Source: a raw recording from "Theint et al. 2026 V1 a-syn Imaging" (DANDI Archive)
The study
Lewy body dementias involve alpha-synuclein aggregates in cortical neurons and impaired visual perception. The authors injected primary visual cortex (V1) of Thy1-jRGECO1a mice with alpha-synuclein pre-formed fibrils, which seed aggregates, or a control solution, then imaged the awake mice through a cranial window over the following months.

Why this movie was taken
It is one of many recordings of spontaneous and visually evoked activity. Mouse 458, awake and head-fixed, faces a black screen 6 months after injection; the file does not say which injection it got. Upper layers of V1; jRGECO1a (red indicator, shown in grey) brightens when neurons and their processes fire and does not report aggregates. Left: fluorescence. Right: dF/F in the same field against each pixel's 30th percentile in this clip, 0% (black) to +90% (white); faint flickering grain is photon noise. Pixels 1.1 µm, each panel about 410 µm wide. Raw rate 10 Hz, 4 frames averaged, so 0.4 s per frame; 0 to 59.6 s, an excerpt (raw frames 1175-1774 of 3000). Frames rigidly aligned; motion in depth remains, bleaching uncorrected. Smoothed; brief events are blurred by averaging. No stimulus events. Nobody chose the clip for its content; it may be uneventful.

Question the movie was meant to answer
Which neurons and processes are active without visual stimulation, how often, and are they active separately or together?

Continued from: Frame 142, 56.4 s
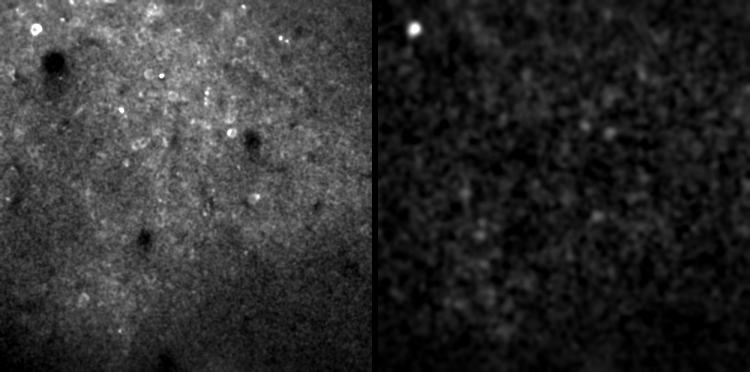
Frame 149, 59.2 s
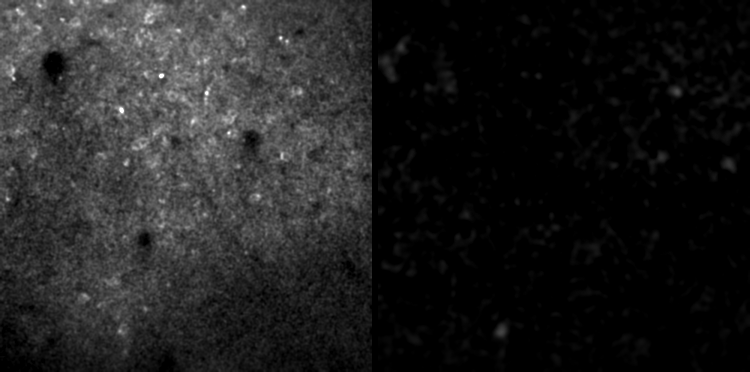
Three pyramidal cells have high calcium together at 56.8 s. The soma above the large vessel is still strong, a mid-field soma that had been a quiet ring is brightly filled, and the soma beside the central vessel, a weak companion at 56.4 s, rises sharply. The neuropil dims slightly and the rings stay in place, so new calcium entry explains the two rises better than a depth shift. Shared input is possible, but staggered bursts could overlap like this. By 57.2 s all three are weak, and the ring above the large vessel persists, which fits calcium clearance.

A second, looser overlap follows at 58.0 s, when about six scattered somata are raised at once while the neuropil climbs by several percent in the usual plane. One beside the large vessel dips and is raised again at 58.8 s. Cells and neuropil rising together would fit a shared input.

At 59.2 s dF/F falls across the field. Most familiar rings remain, so this is probably quieter neuropil with at most slight movement. A lower-field soma is weaker than at 58.8 s but still raised. Over the clip, firing is mostly separate, with brief overlaps of a few cells and no burst of the whole population.

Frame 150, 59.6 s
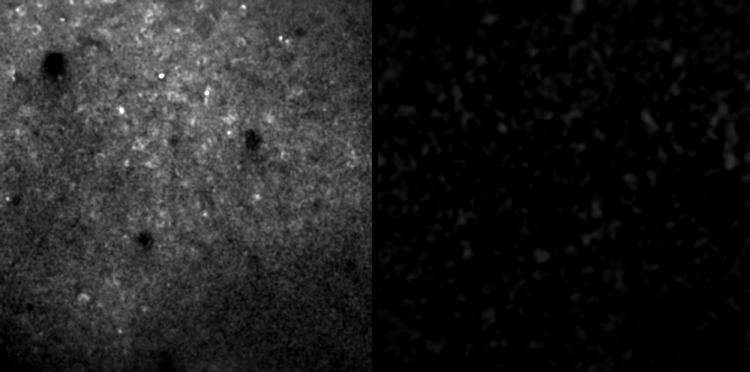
No pyramidal cell is clearly firing as the clip ends, and this silence is probably real. The neuropil stays low, while most familiar rings, including those beside the central vessel, above the large vessel and in mid-field, keep their outlines, so the tissue is close to its usual plane. The lower-field soma that was raised at 58.8 s and weaker at 59.2 s is back at background by 59.6 s, a stepwise fall that fits calcium clearance. The small point left at its place was there throughout and is probably stored sensor. Faint patches toward the lateral edge barely exceed noise.

The compact puncta keep their brightness through the swings of the neuropil, again fitting stored sensor or lipofuscin better than firing. They also show that those swings are not changes of illumination, and unchanged rings argue that most are not changes of depth. The quiet moments of this minute therefore look like lulls in shared neuropil calcium. Brief bursts may still be blurred by 0.4 s averaging, and cells were hidden or exposed mainly from 25 to 27 s, from 36 to 38 s and near 52.4 s, so firing rates remain approximate.

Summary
Pyramidal neurons in upper V1 report firing through jRGECO1a: spikes admit calcium, the sensor brightens, and the signal fades as calcium is cleared, with a half-decay of 0.11 to 0.18 s in V1 of such mice [PMC6181368]. Most visible somata stayed quiet while a few brightened strongly, one or a few at a time, mostly for 0.4 to 1.2 s. Clear single-cell bursts came at 2.4, 8.0, 9.6, 11.2, 13.6, 15.6 and 16.8 s. A soma near the lower vessel was high at 26.0 to 27.2, 29.6 to 30.4, 34.8 to 35.2 and 54.4 to 54.8 s. The largest overlap in an undisturbed plane was at 30.8 s, with about eight somata raised; smaller ones came at 42.4, 56.8 and 58.0 s. The neuropil also rose and fell as a whole by 5 to 15%, for example up at 1.6, 10.0 and 11.2 s and down at 6.8, 28.8, 53.2 and 59.2 s. Rings kept their pattern and fixed puncta did not follow these swings, so most are probably shared calcium in dendrites and axons. Real displacement of the tissue was found mainly from 25 to 27 s, 36 to 38 s and near 52.4 s, mostly with high and not low signal. The clip ended quiet.

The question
Largely answered for cell bodies. Scattered pyramidal somata are active without a visual stimulus, mostly separately. Among 26 followed active cells, the average pairwise correlation was only 0.015, barely above the range expected by chance, and never more than six were high together, which random timing of the same events also produces. The tie to the neuropil is stronger: outside the displaced frames, about 3.0 somata per frame were clearly active when the neuropil was high and 0.8 when it was low. This suggests a weak shared drive, though its source is not recorded and residual motion cannot be fully excluded. The busiest cells had at least four to seven bursts in the minute: the soma beside the central vessel about seven, the one above the large vessel at least five, the one near the lower vessel four. Many others had one to three. These are approximate, because 0.4 s averaging blurs bursts. Fine processes are seen mainly as the collective neuropil signal; a single probable dendrite is faint. The movie cannot show any effect of alpha-synuclein.

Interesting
1. The soma near the lower vessel bursts strongly four times at the same place, with a strand in the same direction at 26.0 and 54.4 s, probably a dendrite. It could be unusually excitable or strongly driven. I am confident that it fires repeatedly, but not that it is abnormal. Longer volumetric imaging, targeted patch recording and later phospho-synuclein staining of the same cell would test this.

2. The neuropil rises and falls across the whole field within 0.4 s, most sharply at 11.2 s, when only one soma fired strongly. In other V1 recordings, neuropil fluctuations not locked to a stimulus are coherent over at least 200 µm while cells are much less correlated [PMC5519560]. Arousal, movement or long-range input could drive it. Confidence is fairly high that most swings are not illumination or depth, and low for the cause. Pupil and running records with a static reference label would help.

3. Compact puncta stay bright from 0.0 to 59.6 s and do not follow the neuropil. They are probably sensor in lysosomes, as shown for jRGECO1a in mouse V1 [PMC4846379], or lipofuscin; persistence is clear, identity is not. Spectral imaging, lysosomal staining and indicator-free littermates could distinguish these, and comparing injection groups would show whether their number tracks pathology.

